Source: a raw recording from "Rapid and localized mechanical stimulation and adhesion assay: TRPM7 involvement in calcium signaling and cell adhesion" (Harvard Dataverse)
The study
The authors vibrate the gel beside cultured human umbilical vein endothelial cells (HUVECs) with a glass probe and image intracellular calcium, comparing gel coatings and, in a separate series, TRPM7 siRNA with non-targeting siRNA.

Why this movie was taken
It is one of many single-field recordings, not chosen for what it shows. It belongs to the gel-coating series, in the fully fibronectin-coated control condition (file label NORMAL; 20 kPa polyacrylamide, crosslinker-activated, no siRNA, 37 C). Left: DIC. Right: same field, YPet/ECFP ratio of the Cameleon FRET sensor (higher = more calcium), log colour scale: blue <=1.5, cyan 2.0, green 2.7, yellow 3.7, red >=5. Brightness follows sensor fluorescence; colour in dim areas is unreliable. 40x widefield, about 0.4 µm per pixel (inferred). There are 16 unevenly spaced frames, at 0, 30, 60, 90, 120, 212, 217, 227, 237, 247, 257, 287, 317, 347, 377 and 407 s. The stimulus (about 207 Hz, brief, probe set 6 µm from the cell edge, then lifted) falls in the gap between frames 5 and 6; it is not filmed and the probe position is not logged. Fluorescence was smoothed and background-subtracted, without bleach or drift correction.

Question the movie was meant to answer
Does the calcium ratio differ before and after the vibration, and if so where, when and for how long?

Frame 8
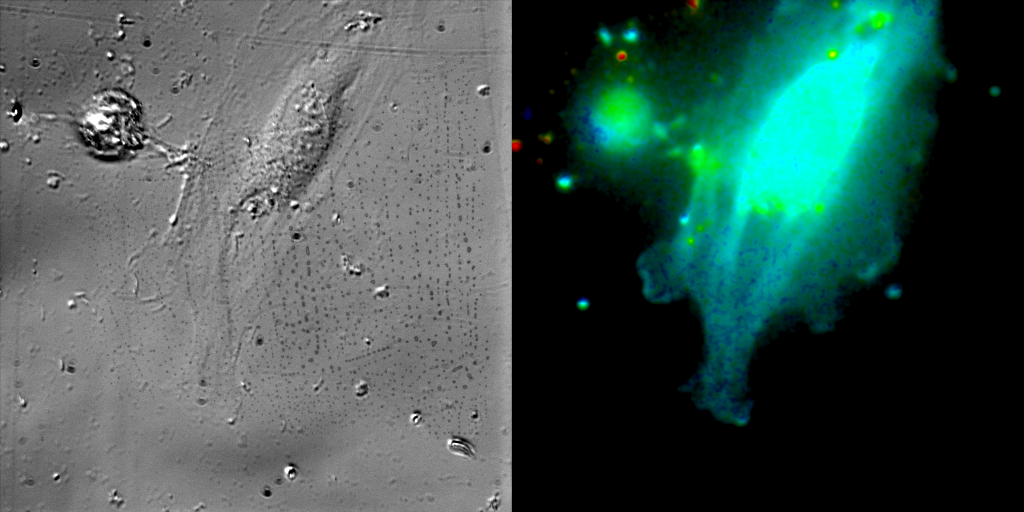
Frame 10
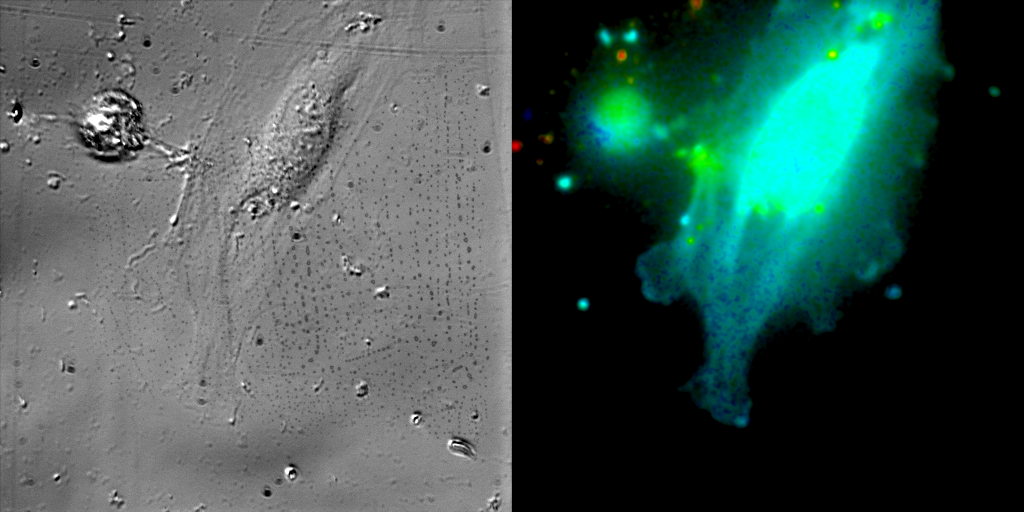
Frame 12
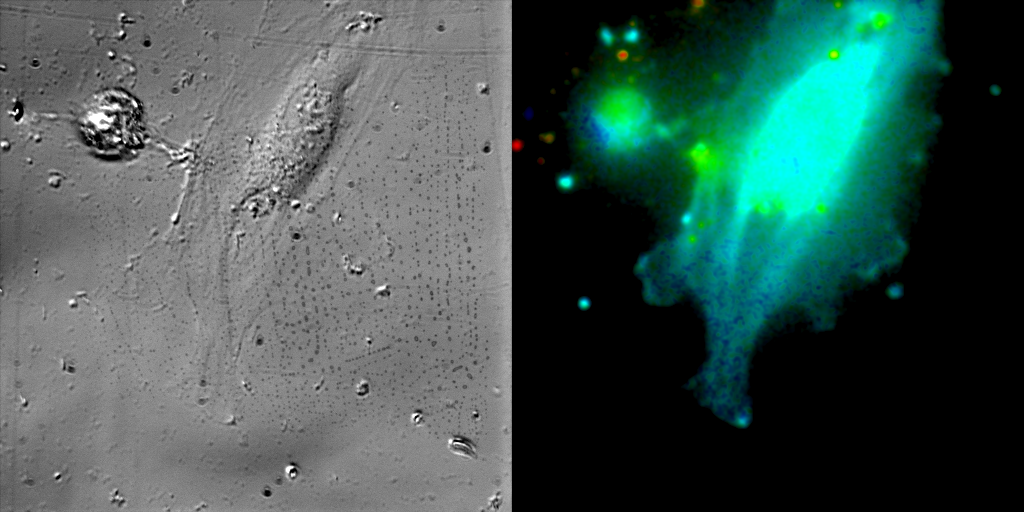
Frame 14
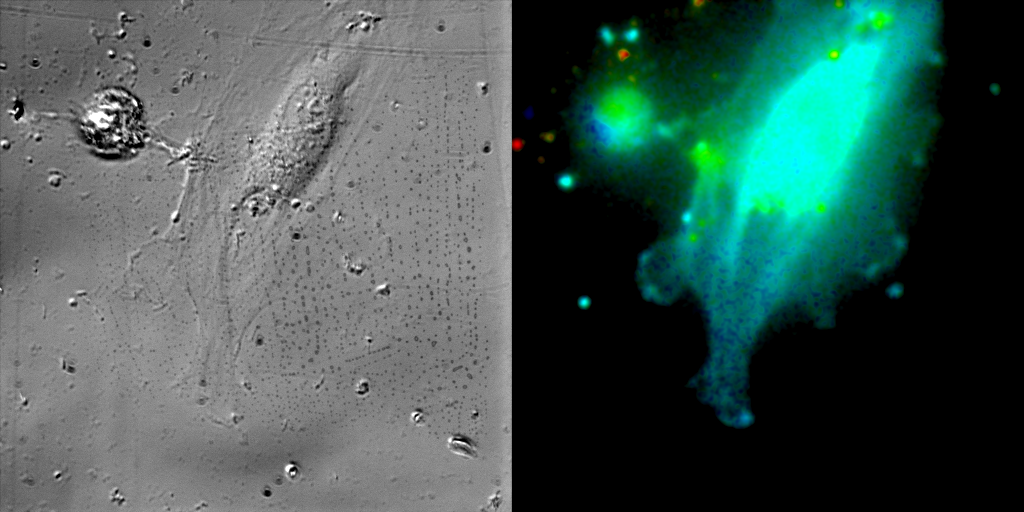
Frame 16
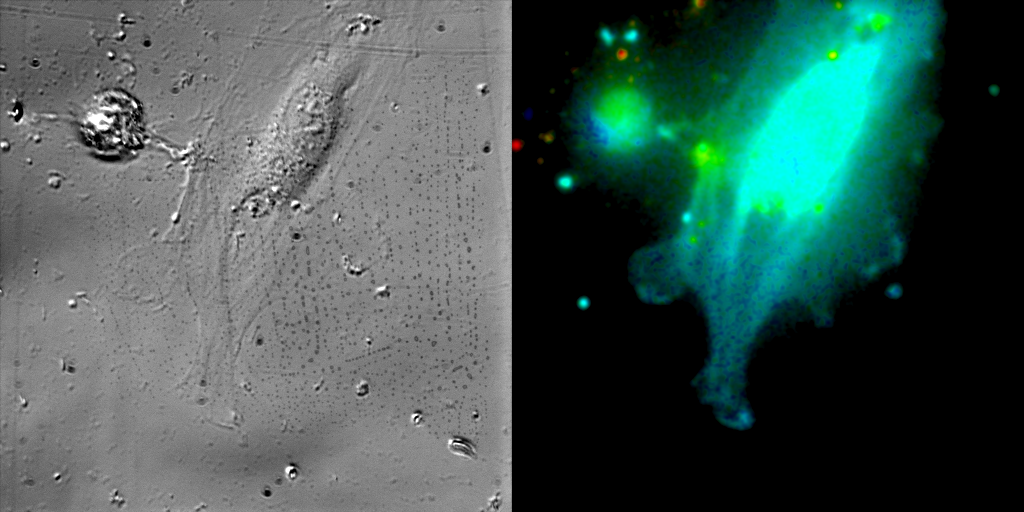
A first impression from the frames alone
Single large local calcium rise about 100 s after imaging resumed, confined to one cell end. Seen: the ratio at this end goes from resting (frame 12) to well over 3 (frame 13, 317 s on the timetable) and back to rest (frame 14), while the rest of the body and the tail stay near 2. It is the largest change in the cell. Inference: it could be local channel entry, ER release that fails to propagate, or the stalled edge of a wave from the unseen part of the cell. A wave that dies inside a single cell would mean the body resists regenerative release. The delay argues against a direct response to vibration but does not exclude a late one. It was sampled once, so its direction, peak and source are unknown.

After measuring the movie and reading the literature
Brief calcium rise at one cell end
One end of a blood-vessel cell showed a real, brief calcium rise about 100 seconds after filming resumed; because 2 of 5 other recordings show similar local rises before any vibration, it need not be a reply to the probe, but its cause was not tested.

The test that would settle the cause, sham-stimulated whole cells filmed fast, cannot be run on this dataset as given to me. What follows rests on one event in one frame, compared with five sister movies.

One end of this endothelial cell, cut off by the top of the field, showed a calcium rise at 317 s, about 105 s after imaging resumed. The ratio was 2.04-2.13 in the other 15 frames and 3.24 in frame 13; mid body (2.10) and tail (1.93) did not change. The observation is right.

It is very probably a sensor signal. Brightness barely changed while the ratio rose, implying YPet up 18% and ECFP down 20% if brightness is their sum, as in a stimulated sister. Most specks stayed put in ratio, two dim ones rose, and frames did not shift or defocus. Processing matters in three ways: smoothing and the colour scale limit precision, widefield averaging weakens signals over thick cytoplasm, and field and timing cut off the source and course. None would create a rise at one end only.

The rise fades smoothly over about 100-150 pixels from the image edge. I infer spread from a source outside the field; a stalled wave is equally possible from one frame.

Was it caused by vibration? Probably not, but untested. With one detector, local rises appear in 3 of 30 baseline frames (in 2 of 5 sister cells, none in this one) and 2 of 59 later frames outside evoked responses. Evoked responses, in 3 of 5 sisters, were present in the first frame and then grew for 5-11 s; here nothing large rose until frame 13. Against this reading: this end was quiet in all five baseline frames, three sisters had no clear baseline event, and two of the three baseline events left a residue after 30 s while this one left none. A small bright spot elsewhere in this cell also changed ratio in baseline.

The idea that the body resists spread is not supported. The change is weaker over thick cytoplasm here, but that holds clearly in 2 of 4 sister events, not in one, and one was hardly testable; one sister cell rose throughout.

The paper describes rises near the probe and says flickers were not noticed. The nearest paper opened, from the same laboratory, classes evoked rises as local or global; a review describes local pulses in migrating cells. What is left is a modest caution: in this assay some local rises are not evoked, and a maximum-based score could include them.

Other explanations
1. Delayed reply to vibration (about 0.2). For: it follows the stimulus, with none at this site before. Against: the delay, and 3 unstimulated events in sisters. Not excluded without shams.
2. Edge of a larger rise or regenerative wave in the unseen part, stalled in view (about 0.3; a mechanism, compatible with either trigger). For: the maximum is on the image edge. Against: smooth decay, no plateau or front. One frame cannot separate a stalled wave from diffusion.
3. The body resists regenerative release (first reader). Not shown. The change is smaller over thick cytoplasm at equal distance (0.04 against 0.08, 61-76 px from the core), but dilution and widefield averaging predict that. Among sister events the thick/thin difference is clear in 2 (other4 vibration response, other6 vibration response), reversed or absent in 1 (other2 frame 2) and hardly testable in 1 (other4 frame 1). One sister cell (other3) rose over its whole mask, body included (45,605 of 45,638 px), so bodies of these cells can be recruited.
4. Light, focus or registration artefact (<0.03): checks. Frame 15 does have speck misregistration.
5. A neighbouring or overlapping cell above the field (about 0.1): no boundary seen in DIC, but the field is cut off.

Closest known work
Nearest: PMC3203865 (opened in passages): same laboratory, HUVEC on gel, ECFP/YPet Cameleon, vibration-evoked rises classed local or global; local ones dominate after thapsigargin or U73122. Same: calcium rises that do not cover the cell. Differs: evoked; the passages read report no unstimulated or late events. Left as new: only that local rises also occur unstimulated in 2 of 5 sister cells, and once about 100 s after imaging resumed here.
PMC4421034 (review, opened in passages): local calcium pulses and flickers at the front of migrating cells, including endothelial leader cells, attributed to IP3 receptors and TRP channels. Differs: small front pulses; this event covers about 10% of the visible cell, and whether this end is a front is unknown.
PMC4422584 (opened): cites TRPM7 flickers of 10 ms to 4 s, not seen by its authors.
PMC6374405 (opened in passages): VEGF-dependent endothelial calcium oscillations in zebrafish; no subcellular spread in what I read. PMC4720519 (not opened): zebrafish endothelial oscillations.
PMC4203723 (not opened): stretch starts calcium oscillations in mesenchymal stem cells; a lead for a delayed mechanical effect, not a test.

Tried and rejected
- Light, focus or registration change: rejected.
- Colour artefact of dim areas: rejected; the top end is bright (V about 160) and unsaturated.
- Brightness as ECFP alone: disfavoured by the noise slope.
- Thick body as a barrier: tested in sister events, clear in 2 of 4, opposite or absent in 1, untestable in 1; one cell rose throughout.
- My earlier statement that sister events vanish within one interval: corrected, two left a residue at 30 s.
- My earlier statement that most sister events show the thick/thin difference: corrected to 2 of 4.
- Direction or speed of travel: not measurable from one frame.
- Two mistaken ROIs (row y=86 on a speck, R=5; a speck ROI that missed) discarded.
- other6 frame 5 as a baseline event: a moving speck with a colour dipole, only 180 px with the common detector.

